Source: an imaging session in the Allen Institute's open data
# Inhibitory neurons in visual cortex pulse with an impatient mouse's checks for water

A thirsty mouse that is still learning a visual task does not simply wait for the signal. This one, when sitting still, checked the water spout about every three and a half seconds with a small shift of the body and a lick or two. With these checks, nearly all the inhibitory neurons recorded in its primary visual cortex became more active together. This pulse was larger than the average ripple caused by each grating flashing on the screen.

The gratings mattered in less obvious ways. Each flash left a brief, shared lull in these cells after it had gone. The stream of flashes as a whole appeared to hold some cells high and others low, by amounts that showed only when it stopped. All of this comes from one hour in one mouse.

## The circuit and the experiment

Inhibitory interneurons control when, and how strongly, the excitatory cells of cortex fire. Other work has sorted them into families. Parvalbumin (PV) cells deliver fast inhibition near the cell body. Somatostatin (SST) cells inhibit dendrites. Neurogliaform cells of layer 1 spread slow inhibition over the topmost dendrites. VIP cells mainly inhibit other interneurons, so more interneuron activity need not mean more net inhibition.

In this adult female mouse, interneurons of all families were targeted with the calcium indicator jGCaMP8s. A two-photon microscope followed 509 of them in a column 400 µm wide, at eight depths from 46 to 318 µm, about 9.5 times a second. Finer timings pool many events and may be off by tens of milliseconds. The top two depths lie roughly in layer 1, and the rest span layer 2/3. The families cannot be told apart here, so every cell-type name attached to a result is a guess. Activity is the percentage change in a cell's fluorescence from its baseline (ΔF/F), and differences are given in percentage points.

The mouse stood on a wheel at an early stage of training. A grating appeared for 250 ms every 750 ms, 4,800 times in all. It repeated until it turned by a right angle, and a lick at that change earned water; 11 of the 170 changes gave water free. There were four gratings, at 0°, 90°, 180° and 270°.

The mouse was impatient: early licks, which postponed the change, cut short 625 of 824 trials. For the first 37 minutes it rarely ran and caught 52 of 64 changes (81%), while also licking at 31% of comparable repeats. After that it ran much more and caught only 23 of 95 (24%).

## Checks recruit nearly every interneuron

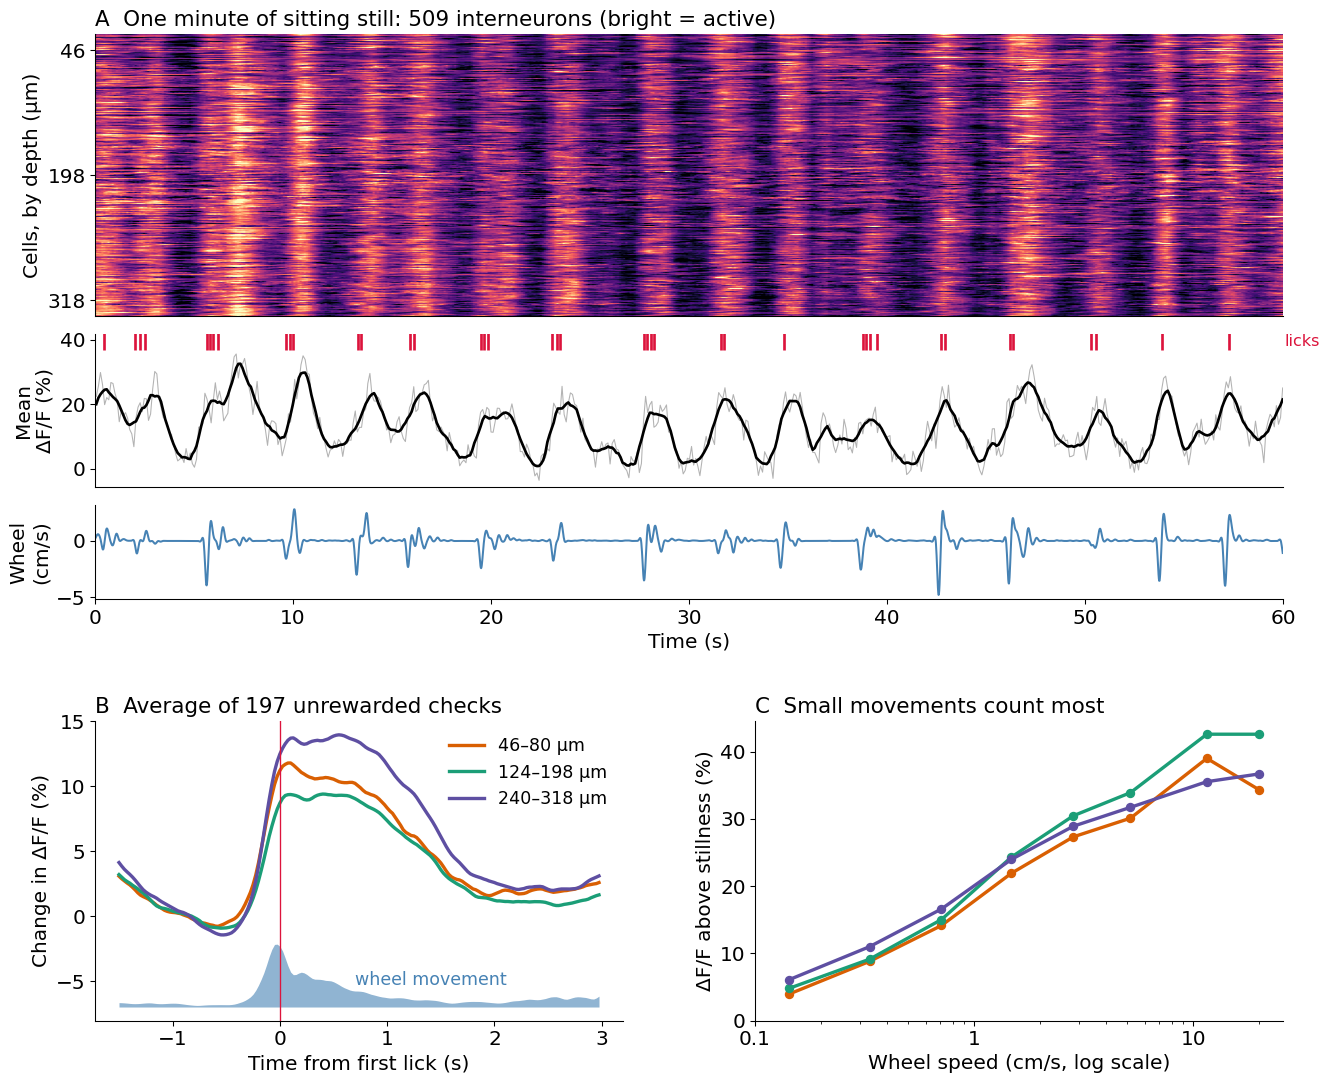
During still periods, mostly in the first half hour, the mouse made 197 unrewarded checks well away from any change of grating. A typical check had two licks and rocked the wheel by about 7 mm in total. The next one followed a median of 3.6 s later, with half of the intervals between 3.0 and 4.1 s. The checks were only weakly tied to the timing of the flashes.

Of the 509 cells, 492 rose with the average check, beyond what randomly shifted times produce, and one fell. The mean rise was 11 points, against 7 points from trough to peak for the average flash. The population rose on 94% of individual checks, so the rhythm can be plain without averaging (panel A). The cells reached half of their rise 150 ms before the tongue touched the spout, at about the same moment as the wheel. The main twitch lasted about 0.3 s, but the cells stayed above half height for 1.6 s (panel B).

The cells seem to follow the break from stillness more than the licking. They rose 8 points with the smallest quarter of twitches and 14 with the largest, and about 5 with the few twitches that had no lick. They did not rise when a moving mouse licked, though they were then already high and the mouse was braking. During 16 rewarded bouts of about 20 licks with little further movement, they rose 15 points and then sank to 6 while the tongue was still working. Seven checks made before the first flash gave no consistent pulse, though the mouse was fidgeting at the time.

Movement of the brain under the microscope is an unlikely cause, because it should brighten some cells and dim others. The surrounding mesh of axons and dendrites, the neuropil, brightened by a similar proportion, but subtracting it fully left a rise in 87% of cells.

In other work, fidgets raised about 26% of excitatory neurons in visual cortex and lowered 21% (Ramadan et al., 2022, eNeuro). The 97% here suggests that interneurons are recruited more uniformly, although the methods differ. A likely cause is a burst of arousal or motor-related input that accompanies the start of an action. Whatever the source, the mouse's guessing habit and its interneurons shared a rhythm of about 0.3 Hz.

## The first centimetre per second matters most

The interneurons' calcium drifted up and down instead of coming in rare bursts. Only 13 cells had strongly skewed, burst-dominated activity. One shared fluctuation carried 39% of all the flash-to-flash variance, and 98% of cells followed it in the same direction.

That fluctuation tracked movement: 472 cells rose with wheel speed and 12 fell. Shuffling at an average of 1–2 cm/s already lifted the population 24 points above stillness. Running at 8–16 cm/s lifted it 39 points, and faster running added nothing (panel C). Up to that ceiling, each doubling of speed added about 5.5 points. Allowing for slow drift, the logarithm of speed predicted 56% of the population's variance in held-out periods, whereas speed itself predicted 17%. Much of what is usually called a running effect was thus present before the mouse ran.

Checks and running did not favour the same cells. Each cell's gain for checks was repeatable, as was its gain for speed (correlations of 0.87 and 0.91 between halves of the data). Yet the two gains were almost unrelated across cells (−0.10). Checks moved the cells at 240–318 µm most, by 14 points against 9 at 124–198 µm. Running reversed that order, with 36 points against 43.

Much of this reflects how quickly cells follow movement. The two thirds that followed the wheel within half a second rose 12 points with checks and 32 with running, the slower third 6 and 46.

Locomotion is known to activate PV, SST and VIP cells alike during visual stimulation (Pakan et al., 2016, eLife), and sensitivity to brain state differs between molecular subtypes (Bugeon et al., 2022, Nature). One guess is that deeper cells follow a quick rise in local excitation, while more of the upper cells accumulate a slower signal such as acetylcholine. A single input, read by cells that clear calcium at different rates, could produce the same pattern.

## Interneurons dip together after each flash

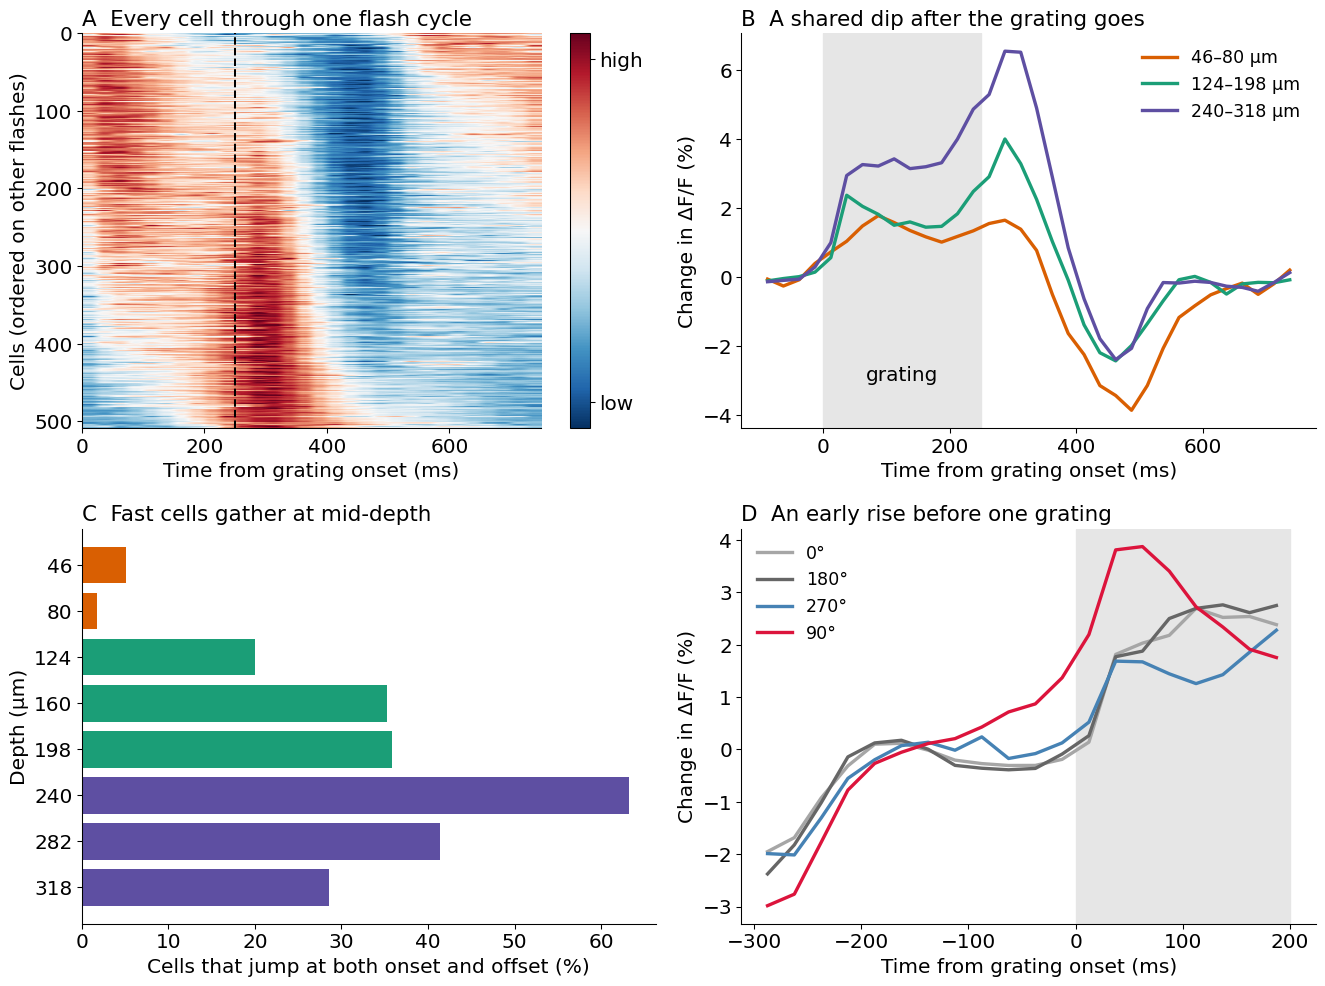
The cells disagreed about when to be most active. Of the 509, 211 peaked in the first 150 ms of the grating and 276 peaked around its disappearance. They agreed far better about when to be quiet. Between about 290 and 460 ms after onset, 490 cells fell, by 6 points on average. For 74% of cells the lowest moment of the whole cycle came 150–275 ms after the grating had gone (panel A). The fall occurred on 94% of single repeats and at every depth. The neuropil fell too, and subtracting it fully left about half of the fall, though 88% of cells still showed one.

On average this was more than a response fading away. The population sank 2–4 points below its level before the flash, and 347 cells then rebounded while the screen was still blank (panel B). The fall was present without licking, both in stillness (5.0 points) and in running (6.6). The undershoot and rebound, however, belonged mainly to stillness, where each was about 3 points. During running each shrank to a point or less, leaving little more than a fading response.

A lull shared by such different cells suggests that they briefly lose a common excitatory drive. Familiar stimuli are known to set off oscillations near 5 Hz in mouse visual cortex (Gao et al., 2021, Journal of Neuroscience), and the dip could be one trough of such a rhythm. That is a guess. Excitatory cells were not recorded, so the dip may be either a window of released inhibition or a pause of the whole circuit.

## Fast cells are nearly absent from layer 1

About 150 cells (29%) jumped within 75 ms of both the appearance and the disappearance of the grating. Only 4 of the 114 cells at 46–80 µm did so. The share climbed to 63% at 240 µm and fell back to 29% at 318 µm (panel C).

These cells form one end of a continuum, and the neuropil carries a similar signal that also peaks at 240 µm, so the count is uncertain. With the neuropil fully subtracted, 76 cells remained. The depth profile was the same, with none in layer 1 and 40% of the cells at 240 µm.

PV cells are the natural candidates. They are known to be missing from layer 1 and to receive strong, fast feedforward excitation. On this reading, lower layer 2/3 receives a pulse of inhibition at each abrupt change of the image, whether stripes arrive or leave. Layer 1 cells largely miss those pulses but share the dip that follows.

## One grating is preceded by an early rise

During repeats of the 90° grating, the interneurons began to climb before the next flash appeared (panel D). They gained 0.8 points over the last 100 ms of the blank, while before the other three gratings they stayed flat. This small effect appeared in 29 of 32 long runs of the 90° grating, against 37 of 81 runs of the others, which is about chance. The 270° grating has the same orientation and did not produce it.

A clock error would affect all four gratings, and the difference remained after allowing for wheel movement and licks. The rise was absent before an unpredictable switch to 90°, so it probably depends on the flashes that came before.

VIP cells are known to ramp up between familiar natural images in this task (Garrett et al., 2020, eLife), and 90° was the grating shown most in this session, on 33% of flashes. The rise could therefore be a learned, stimulus-specific expectation. Several facts count against that. Three quarters of all cells leaned the same way, which is too many for one family. The excess over the other gratings shrank from 1.4 points in the first half hour to about half that in the second. During running, the 180° grating showed a similar rise. A slow rebound from the preceding flash, or an unrecorded eye movement, would explain it as well.

## When the flashes stop, the population splits

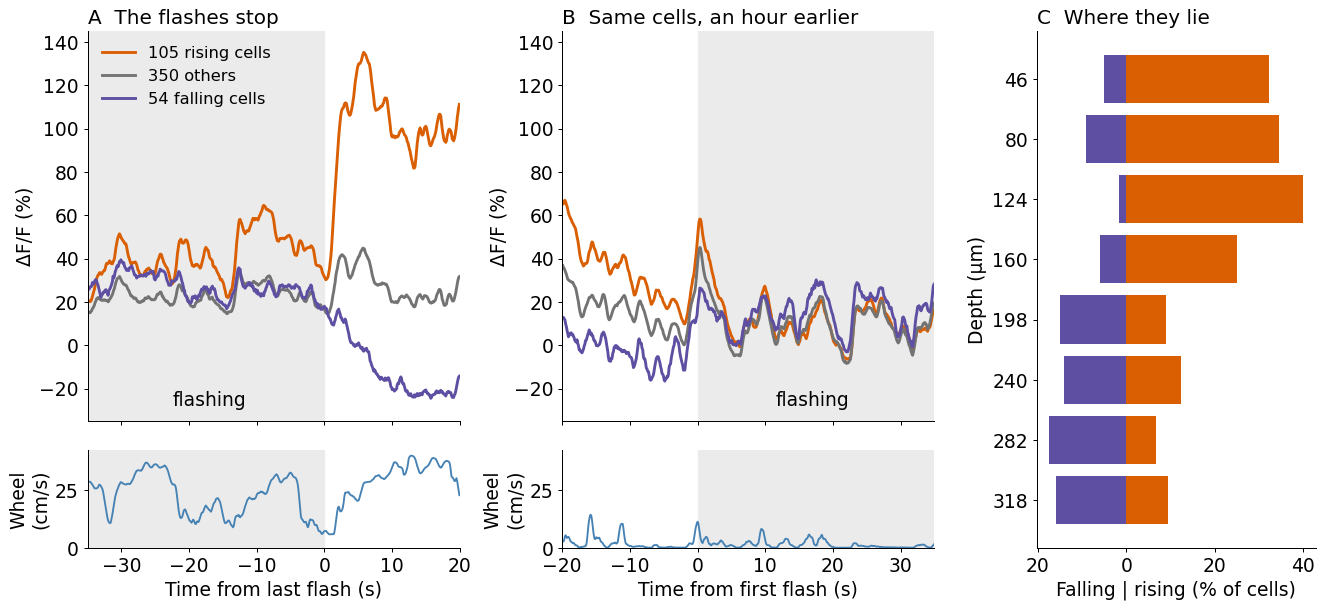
The recording continued for 20 s after the last flash, with the mouse running and the screen presumably grey. The population mean settled only 7 points above its level during the preceding minute's running, but single cells moved far apart (panel A). In all, 105 cells rose by more than 30 points, and by 59 on average. Another 54 fell by more than 30 points, and by 48 on average. In these groups, each flash's ripple was only 6 and 10 points. The spread of changes across cells was 35 points, against at most 23 in comparable stretches of running during the task.

The rising cells were mostly superficial. They made up 33% of cells at 46–160 µm and 9% of those below. The falling cells showed the opposite bias, at 5% and 16% (panel C).

This was a single event, and the mouse also sped up, from 21 to 34 cm/s, although the split was as large against similarly fast running just before. The rising cells were especially sensitive to running and had twice come close to the same level during the task, so arousal may explain part of their rise. The falling cells are the cleaner case, because they sank well below anything they had sustained in the whole hour.

The blank period before the first flash gives an independent test, with the mouse fidgeting in short bursts (panel B). The rising cells were then 18 points above their early task level, though sinking throughout, and the falling cells 22 points below it. Across all cells the two blank periods agreed with a correlation of 0.46, just above the best of 108 control comparisons within the task (0.43).

The half second between flashes is therefore probably not a resting state. The stream of gratings seems to hold interneurons at new levels, and their calcium takes seconds to return. High-contrast gratings are known to suppress many VIP cells and to drive SST cells, and the two families inhibit each other (Millman et al., 2020, eLife). Superficial VIP-like cells escaping from deeper SST-like cells would fit the split.

Pairs of cells that fluctuated together during the task still tended to in the blank periods (correlation 0.48, against 0.52–0.84 for equally short task samples).

## Orientation is held in the cells' standing level

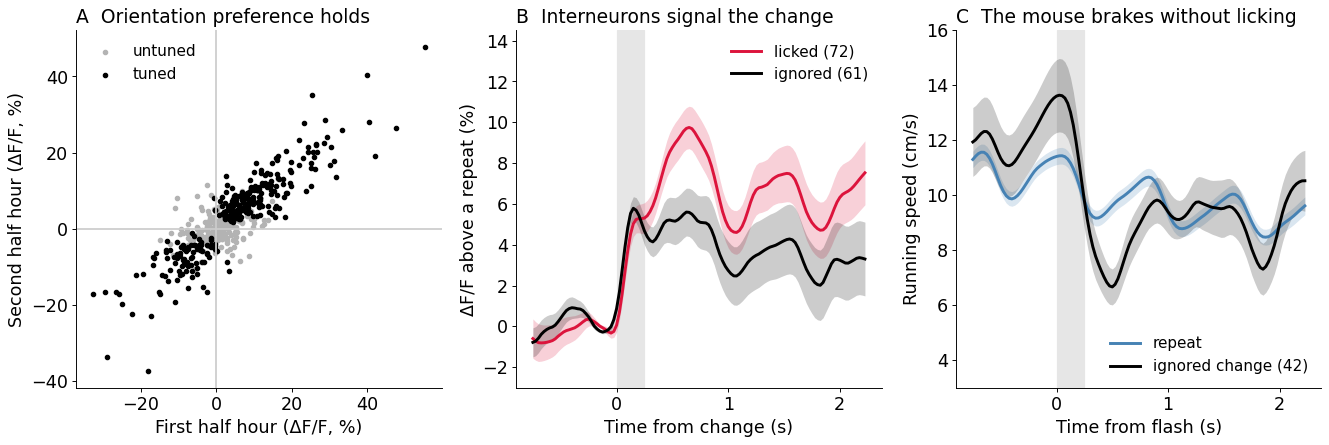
With movement and licking allowed for, 293 cells (58%) sat at different levels for the two orientations, where shuffled labels gave about one such cell. The median difference among them was a modest 8 points, and 198 of them preferred the 0°/180° orientation.

These preferences were stable even though the mouse's behaviour changed so much. Panel A shows each cell's difference between the orientations in the two half hours, which correlate at 0.86. Of 190 cells tuned in the first half, 187 kept their preference in the second.

Together, the cells identified the orientation of a single repeat more than 99% of the time, using a readout learned in the other half hour. They did equally well in the last 200 ms of the blank between flashes. Lingering calcium could account for this, so it does not show that the cells fire through the gap.

The population also distinguished gratings 180° apart, on 89–99% of flashes. Such gratings should differ only in where the stripes fall. The interneurons probably inherit small, fixed biases for both orientation and stripe position from the excitatory cells that they pool.

## Changes register even when the mouse does not lick

A new orientation raised the population by 8.4 points, against 2.9 for the repeat before it. Within the first 240 ms, well before the typical lick at about 510 ms, 369 cells (72%) responded more to a change than to a repeat. None responded reliably less.

This early excess did not detectably predict the mouse's choice. It was 4.3 ± 0.6 points for 72 changes that drew a rewarded lick and 5.3 ± 0.5 for 61 that drew no lick at all (mean ± standard error). The two traces parted only later, as the mouse moved to drink (panel B). Nearly all the ignored changes came late in the session, during more running, which could have masked a small difference.

The ignored changes also reached the mouse's legs. On the 42 that came while it was running, it braked from 12.1 to 7.5 cm/s within about half a second. On repeats it slowed only from 10.6 to 9.7 (panel C). Late in the session it still caught 38% of changes when nearly still, against 7% when running. The collapse in performance therefore looks more like lapses of interest than a failure to see.

The simplest guess for the change signal is adaptation. Repetition would weaken the excitatory inputs tuned to the current grating, and a new orientation would arrive through fresh ones. Interneurons that pool both sets would respond to a change in either direction, whether or not the mouse goes on to act.

## What this session suggests

In this mouse the interneurons carried several signals at once. Their common level followed movement, even a twitch. The ongoing stream of gratings appeared to decide which cells sat above or below that level, and each flash added a small ripple that ended in a shared lull. A stable record of the grating survived all of this.

Pupil and eye position were not available, so movement cannot be separated from the arousal that comes with it. The focus also drifted by 3–11 µm, which makes slow changes across the hour hard to interpret. One prediction follows for later training: if the mouse learns to wait quietly, the 0.3 Hz pulse should fade with its checks, without any change in the cortex itself.

